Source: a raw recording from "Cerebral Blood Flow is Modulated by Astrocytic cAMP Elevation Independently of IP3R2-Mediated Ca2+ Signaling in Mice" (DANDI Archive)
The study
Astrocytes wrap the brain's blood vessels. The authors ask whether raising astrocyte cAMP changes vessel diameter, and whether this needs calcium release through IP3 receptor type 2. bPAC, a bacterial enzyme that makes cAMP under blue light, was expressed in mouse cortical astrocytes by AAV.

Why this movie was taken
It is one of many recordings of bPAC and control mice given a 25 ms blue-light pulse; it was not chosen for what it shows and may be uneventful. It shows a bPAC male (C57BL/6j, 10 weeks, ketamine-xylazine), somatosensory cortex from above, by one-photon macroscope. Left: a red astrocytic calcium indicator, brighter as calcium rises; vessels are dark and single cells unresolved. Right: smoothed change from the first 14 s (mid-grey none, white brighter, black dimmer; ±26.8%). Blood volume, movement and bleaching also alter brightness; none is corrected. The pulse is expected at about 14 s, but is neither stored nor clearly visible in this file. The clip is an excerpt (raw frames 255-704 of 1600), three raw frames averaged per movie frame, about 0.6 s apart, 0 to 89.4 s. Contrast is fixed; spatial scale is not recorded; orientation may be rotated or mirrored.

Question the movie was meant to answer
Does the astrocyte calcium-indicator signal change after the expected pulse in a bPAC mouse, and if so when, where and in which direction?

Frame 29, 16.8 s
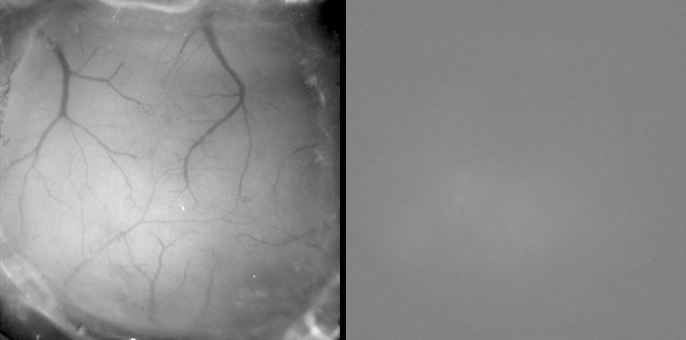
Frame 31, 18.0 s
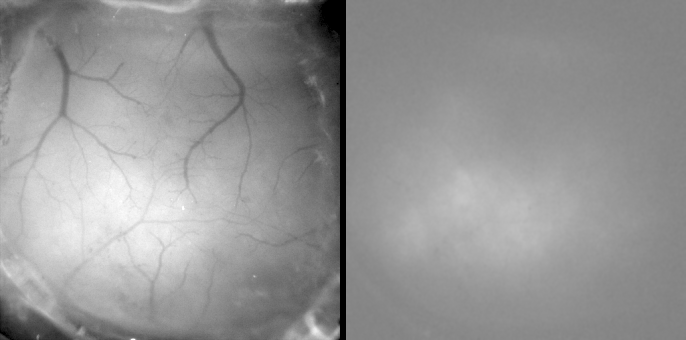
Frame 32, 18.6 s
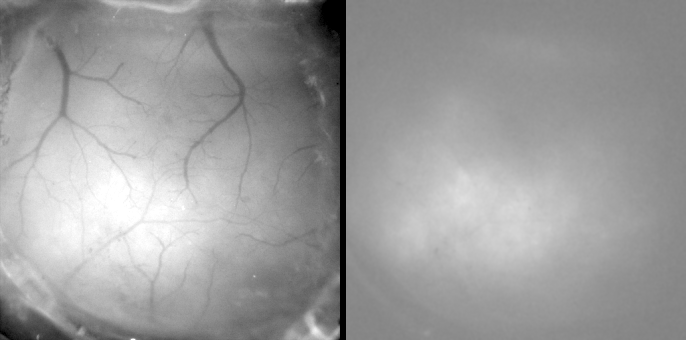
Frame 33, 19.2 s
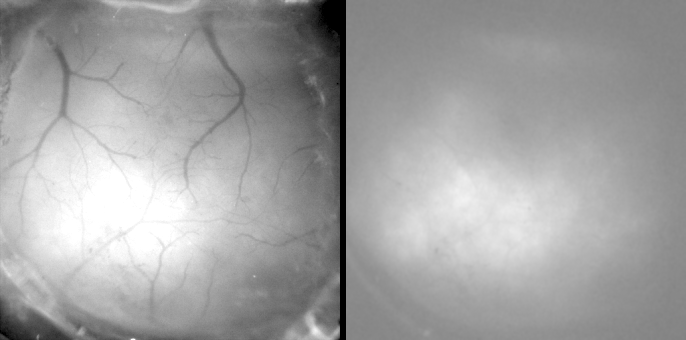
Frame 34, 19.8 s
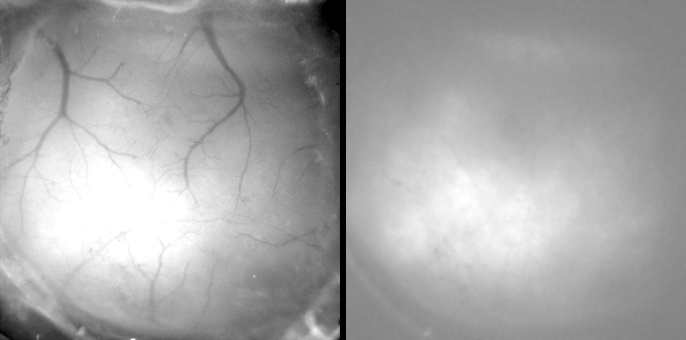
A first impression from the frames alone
Large, nearly synchronous astrocyte indicator rise that starts about 2 s after the expected pulse and accelerates for several seconds. Frames: nothing patterned before about 15.6 s, then a patch with fixed lobes brightens by about 4% at 16.8 s, 13% at 18.0 s and 21-22% at 19.2 s, and passes the 26.8% limit by 20.4 s. No front advances, and earlier notes put regions reaching a fifth of their own peaks within about 0.8 s of one another. Established: gap-junction or ATP-driven astrocyte waves usually move tens of micrometres per second, probably too slowly for this; two control recordings in the notes lack the rise. Inference: cAMP made in parallel in many cells crosses a shared threshold and recruits calcium, which would give both the lag and the acceleration. The lag may carry the mechanism: Epac-phospholipase C, PKA-sensitised IP3 receptors, or a relay through neurons or noradrenaline. An intracellular pH change could also brighten a pH-sensitive red indicator.

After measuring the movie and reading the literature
Delayed, nearly synchronous astrocyte calcium-signal surge in light-pulsed cortex
In four of four recordings from three mice carrying a light-driven cAMP enzyme, and in neither of two control mice, a red astrocyte calcium-sensor signal climbs over a wide patch of cortex almost at once, seconds after the expected light flash, but the flash time was not stored.

The pulse time was not stored, and neither cAMP nor calcium was measured independently, so the '2 s lag' and its cause are untested here. What is seen is a large rise in the red astrocyte signal in 4 of 4 bPAC recordings from three mice and in 0 of 2 control recordings.

In this movie cortex is flat until about 15.6 s. A fixed patch then brightens to 4%, 12.5% and 21% at 16.8, 18.0 and 19.2 s, steepening until 18.6 s before passing the display limit. Movement, duplicated frames and display processing do not explain it. Frames averaged to 0.6 s blur fine timing.

The reader's near-synchrony holds: tissue reaches 20% of its own peak within 0.72 s, whereas simulated fronts at 10-40 px/s spread over 2.5-13.7 s even when light scatter is added. It is not perfectly flat. The centre leads by about 0.4 s, and the left edge trails the right, in 4 of 4 movies. A shared light field, expression pattern or anatomy could do this, as could fast recruitment.

The 'shared threshold' is neither required nor excluded. In the main movie, smooth growth from an assumed pulse at 14.1 s fits. In two of four movies a start at 15.3-15.8 s fits clearly better, meaning a real delay or a later pulse.

Stronger recordings also rise faster. The 20%-50% interval, which needs no pulse time, is 1.09 and 1.26 s in the two strong recordings, both from one mouse, and 1.45 and 1.61 s in the two weak ones, in clipping-free tissue. Five of six pairs are in order, the weak pair is reversed, and within the main movie local strength does not predict onset. So this is a strong-against-weak contrast from three mice, not a dose curve.

Best explanation, by inference: cAMP made in parallel drives a multistep calcium rise. A neuronal or noradrenergic relay and a pH effect on the sensor remain open. Photoswitching is unlikely because it decays in about a second and controls lack the rise, if they carry the same sensor.

The nearest paper opened, PMC8019746, reports Gq-opsin astrocyte calcium starting 5.7 s after weak and 2.8 s after strong light. What is left as new is the cyclase trigger, about which a review is cautious for Gs receptors, and the timing map. The source paper could not be reached (record only) and very likely plots the rise itself. A stored trigger, graded pulses, unclipped 5 Hz data, IP3R2 knockouts and a calcium-insensitive red protein would decide.

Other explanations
1. Slow astrocyte wave (gap junction or ATP). Against: 10-40 px/s fronts give spreads of 2.5-13.7 s with or without scatter; observed 0.59-0.72 s. Pixel size is unknown, so this is per pixel. Probability 0.04 as main cause; fast local recruitment behind the centre-first order is open.
2. Relay through neurons or noradrenaline. For: fits synchrony and lag; intense light made opsin-negative astrocytes respond at 5.59 s (PMC8019746). Against: centred on a patch; anaesthesia. Not tested. Probability 0.2.
3. Blue-light photoswitching of an R-GECO-type indicator. Against: half-lives 0.56-0.94 s (PMC3586699), here growth for seconds; absent in 2 of 2 controls, if sensor and light match (not stored). Probability 0.02.
4. pH or another effect of cAMP on the indicator. Not distinguishable. Probability 0.15.
5. Movement or blood volume. No motion. One trunk's equivalent width grew from about 8.1 to 8.4 px (main) and 9.2 to 9.55 px (movie 21), above baseline scatter of 0.08-0.09, and it darkened relative to its flanks; this may be slight dilation or brighter flanks. More blood should darken tissue, so it cannot make the rise but may shape the dip. Probability 0.03.
6. Scattered core light as the main flank signal. Flanks lag the core, so not alone. Probability 0.1.
7. Pulse-time differences between recordings. Could explain t20 differences and late fitted starts, not the changing 20%-50% interval.
8. Centre-first order from light field, expression or similar mounting of mice: not separable.

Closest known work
Nearest: PMC8019746 (opened, passages): blue light on Optoα1AR (Gq) cortical astrocytes in vivo; calcium onset 5.71 s with weak, 2.76 s with strong light. Same: lag of seconds, shorter with stronger light. Left as new: a cyclase instead of a Gq receptor, widefield near-synchrony and a repeated centre-first order.
PMC10487464 (opened): Gq-opsin astrocyte calcium without vessel change; different actuator.
PMC10083367 (opened review): endogenous Gs receptors not reported to raise astrocyte calcium; Gs-DREADD does.
PMC6981284 (opened): noradrenaline calcium blocked by alpha-1, cAMP by beta antagonists; cAMP was not the trigger.
PMC12554215 (opened): red-light cyclase in cortical astrocytes; blood flow and synaptic potentiation; no astrocyte calcium trace in the passages read.
PMC5544736 (opened): bPAC raises cAMP in HeLa cells; no bPAC calcium.
PMC13355343 (opened): calcium drives cAMP, the reverse direction.
PMC3586699 (opened): R-GECO1 photoswitching.

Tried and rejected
Went against this reading: a pulse-start power law loses to a later start in 2 of 4 movies; strength-speed order fails for 1 of 6 pairs and is absent for t20 within the main movie; clipping shortens core timing, so core lag comparisons were dropped; earliest and brightest points differ.
Rejected: a pulse mark at 13.8-14.4 s; duplicated frames and movement; scatter making slow fronts look synchronous; dead time plus straight line, worse than fixed power law in 4 of 4.
Not possible: unclipped 5 Hz data, dose, pulse trigger, controls' sensor identity. All ten searches used; one guessed id was unrelated.

